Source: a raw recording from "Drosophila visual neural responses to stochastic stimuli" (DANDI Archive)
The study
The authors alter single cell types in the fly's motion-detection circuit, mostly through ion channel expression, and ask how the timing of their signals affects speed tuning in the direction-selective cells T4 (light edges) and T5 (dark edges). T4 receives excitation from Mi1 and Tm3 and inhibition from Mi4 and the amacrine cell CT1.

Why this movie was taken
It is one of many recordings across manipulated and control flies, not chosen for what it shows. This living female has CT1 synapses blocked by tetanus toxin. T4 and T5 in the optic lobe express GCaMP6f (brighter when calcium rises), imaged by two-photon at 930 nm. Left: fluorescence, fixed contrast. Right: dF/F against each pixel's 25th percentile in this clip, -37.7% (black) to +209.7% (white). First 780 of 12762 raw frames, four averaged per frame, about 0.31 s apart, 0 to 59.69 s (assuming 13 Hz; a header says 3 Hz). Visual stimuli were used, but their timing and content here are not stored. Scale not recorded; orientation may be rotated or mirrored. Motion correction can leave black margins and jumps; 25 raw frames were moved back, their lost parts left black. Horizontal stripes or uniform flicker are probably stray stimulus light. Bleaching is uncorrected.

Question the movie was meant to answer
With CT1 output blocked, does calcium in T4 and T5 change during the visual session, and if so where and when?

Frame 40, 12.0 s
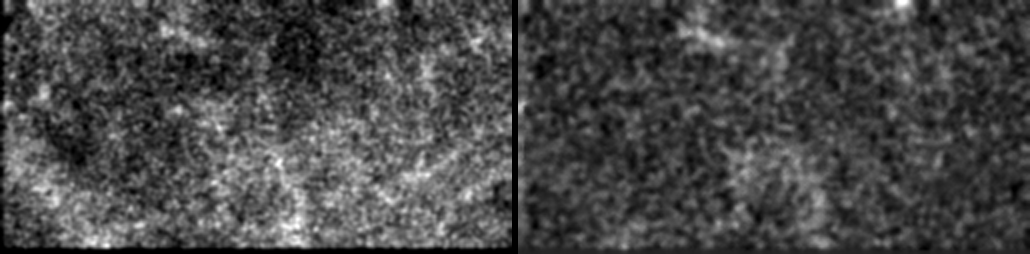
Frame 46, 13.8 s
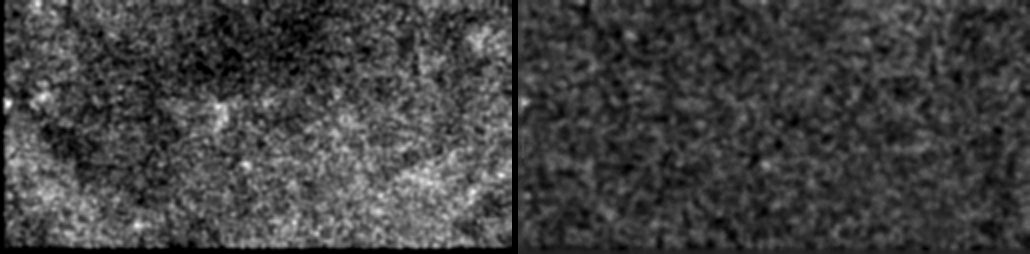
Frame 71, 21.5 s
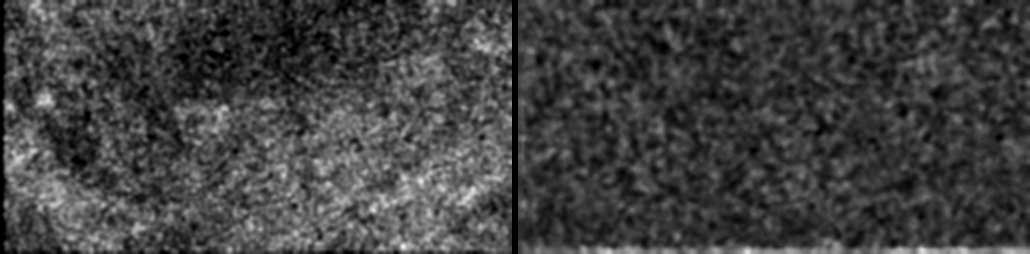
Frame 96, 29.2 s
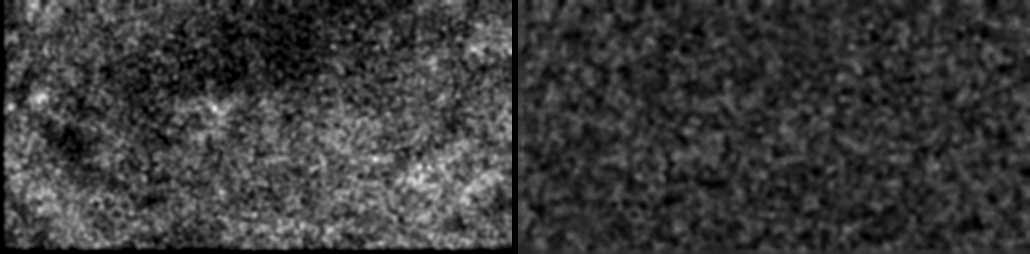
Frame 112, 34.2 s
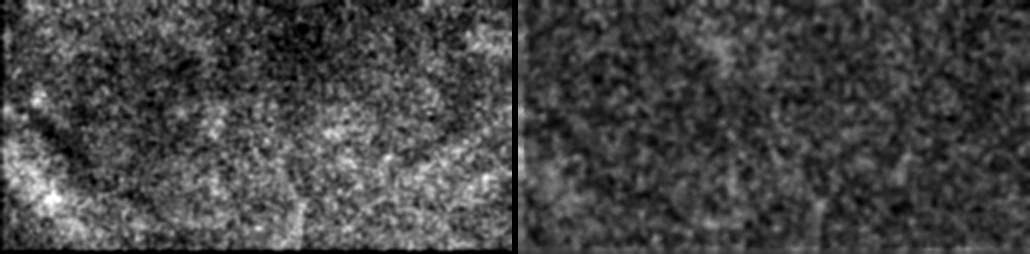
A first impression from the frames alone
One patch of neuropil is active on both light rises and light falls, so ON and OFF signals may meet there. Seen: nearly the same small region lights at 12.0 s (strand) and 34.5-34.8 s (beads) as stray light rises, and again at 24.3-25.5 s (edge spot) and 47.4-48.3 s (lumpy patch) around the start of light falls. The notes treat these as separate episodes. Known: T4 and T5 cells with the same preferred direction end in the same lobula plate layer, whereas their dendrites lie in different neuropils. Inference: this patch may be lobula plate, with T4 terminals active on rises and T5 terminals on falls. If so, one site could be used to compare both pathways without CT1 release. The 24.3 s spot lies at the very edge and is the weakest member.

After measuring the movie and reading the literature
Light and dark edges light neighbouring, partly shared spots
In one fly a small brain patch brightened during two of three rises and both falls of the stimulus light, mostly in neighbouring spots with one small shared core, which fits the known mingling of light-edge and dark-edge motion cells but cannot show which brain layer it is.

Untestable with these files: which neuropil or layer the patch is, what the screen showed, and whether one cell carries both polarities. The lobula plate reading therefore stays open.

In one fly, one patch beside the dark gap brightened in 2 of 3 light rises and 2 of 2 light falls (z 6.3-13.3, against at most 2.8 outside ramps). The third rise gave nothing, but the clip ends before that sweep finishes and those frames jump. Stray light and tissue shift do not explain the four events. Polarity is inferred from background ramps shared by the movies and cleanest in the CT1 control.

The ramps look like moving edges. In that control, activity sweeps across the tissue; ON and OFF sweeps of one cycle share their order, and the ON sweep reverses in the next (+0.82, +0.96, -0.89). The OFF reversal was not seen (-0.10), and in the main fly ON reversal is weak (-0.35).

"Nearly the same small region" holds only coarsely. ON maps repeat (0.66). OFF maps agree less (0.43, not above the shift null, with one event cut by the edge). All four ON-OFF pairs are low (0.04-0.19), though each map is reliable. OFF-only pixels are silent on rises; ON-only pixels respond weakly on falls too. Most active pixels thus favour one polarity and lie beside those of the other.

A small core is shared. In 4 of 4 splits it responded in held-out events of both polarities. ON and OFF averages each peak there, about 3 display px apart, so sideways blur from other OFF spots is not enough; overlapping processes or depth blur remain. OFF1 alone shows no clear peak there.

T4 and T5 sharing lobula plate layers by preferred direction is established, and the CT1 control maps fit it. The patch does not look like one clean layer: it responds in both cycles for each polarity. Mixed layers or off-axis motion could do this.

CT1 block is not shown to matter. Both-polarity pixels exceed the shift null in two controls and the Tm3 fly, at 1.7-1.8 times chance, against 2.2 in the main fly, whose whole-field overlap is within its null. Neither other TNT fly repeats it: one is uninformative, one has ON only.

The source paper could not be opened, and the record is silent. Haag 2017 is the nearest paper opened; published work already sorts T4 and T5 terminals with ON and OFF edges. Nothing clear is left as new. I judge this an ordinary neighbouring of two labelled cell types.

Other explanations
(1) One clean lobula plate layer of co-tuned T4 and T5 terminals (first reader). For: established layering; co-located core; same-direction ON/OFF maps match in the CT1 control (0.54, 0.45 against 0.13, 0.01). Against: the patch responds in both cycles for each polarity (median direction index ON 0.46, OFF 0.40), most active pixels sort by polarity, and in main same-direction matches are low (0.18, 0.09). Off-axis motion could explain the first point. About 17%.
(2) Single cells responding to both polarities, for example through lost CT1 inhibition. For: co-located maxima and held-out core. Against: both-polarity pixels also exceed the null in both controls; no single cells resolved. About 8%.
(3) Stray light or motion. Against: localised shapes survive median removal; shifts at most 2-3 px in frames 6-185; OFF responses rise while light falls. About 2%.
(4) Spontaneous activity coinciding with ramps. For: only 4 events, chance odds near 0.03, third rise missed. Against: ON map repeats; no comparable event outside ramps. About 3%.

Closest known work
Nearest: PMC5582866 (opened; Haag 2017). T4 and T5 of each preferred direction project to one of four lobula plate layers; ON and OFF edges give direction selectivity about 0.8. Same: both polarities in one neuropil. Differs: layers identified there; here layer unknown, single trial. Left as new: nothing beyond one unplaced example with CT1 blocked.
PMC4496578 (opened): T4 and T5 subtypes end in the lobula plate stratum set by preferred direction; T4 ON, T5 OFF. Review.
PMC13211874 (opened): T4/T5 terminals imaged with ON and OFF edges in four directions, pixels sorted by contrast and direction; blocks C2/C3, not CT1.
PMC5047565 (opened): layered T4/T5 maps to gratings; no polarity comparison in passages read.
PMC8371135 (opened): CT1, Tm2 and Tm9 carry ON information to T5; relevant to rival 2.
PMC6338461 and PMC5737883 (opened): circuit background; nothing closer in passages read.
Maisak 2013, cited in several of these, was not available to open.

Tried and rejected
Stray light and misregistration as causes. phase_cross_correlation failed on an argument and was replaced by FFT correlation. Noise as the reason ON and OFF maps differ. Full absence of overlap: dropped after the held-out test. Sideways blur as the whole cause of the core: weakened by its own OFF maximum. My earlier statement that controls overlap at least as much: withdrawn, because relative to chance they are similar (1.7-1.8 against 2.2) and the raw shares follow how much area responds. TNT versus control comparison: too few flies.
PROCESSING. Averaging four frames (0.31 s) could merge successive ON and OFF events only within 0.31 s, and these are over 10 s apart. Smoothing widens spots (noise correlation 0.59 at 3 display px, 0.12 at 6), so 3-5 px offsets are unresolved. One-plane imaging can merge depths. The excerpt holds one trial per condition and cuts the third rise. Cropping truncates the 24.3 s event.

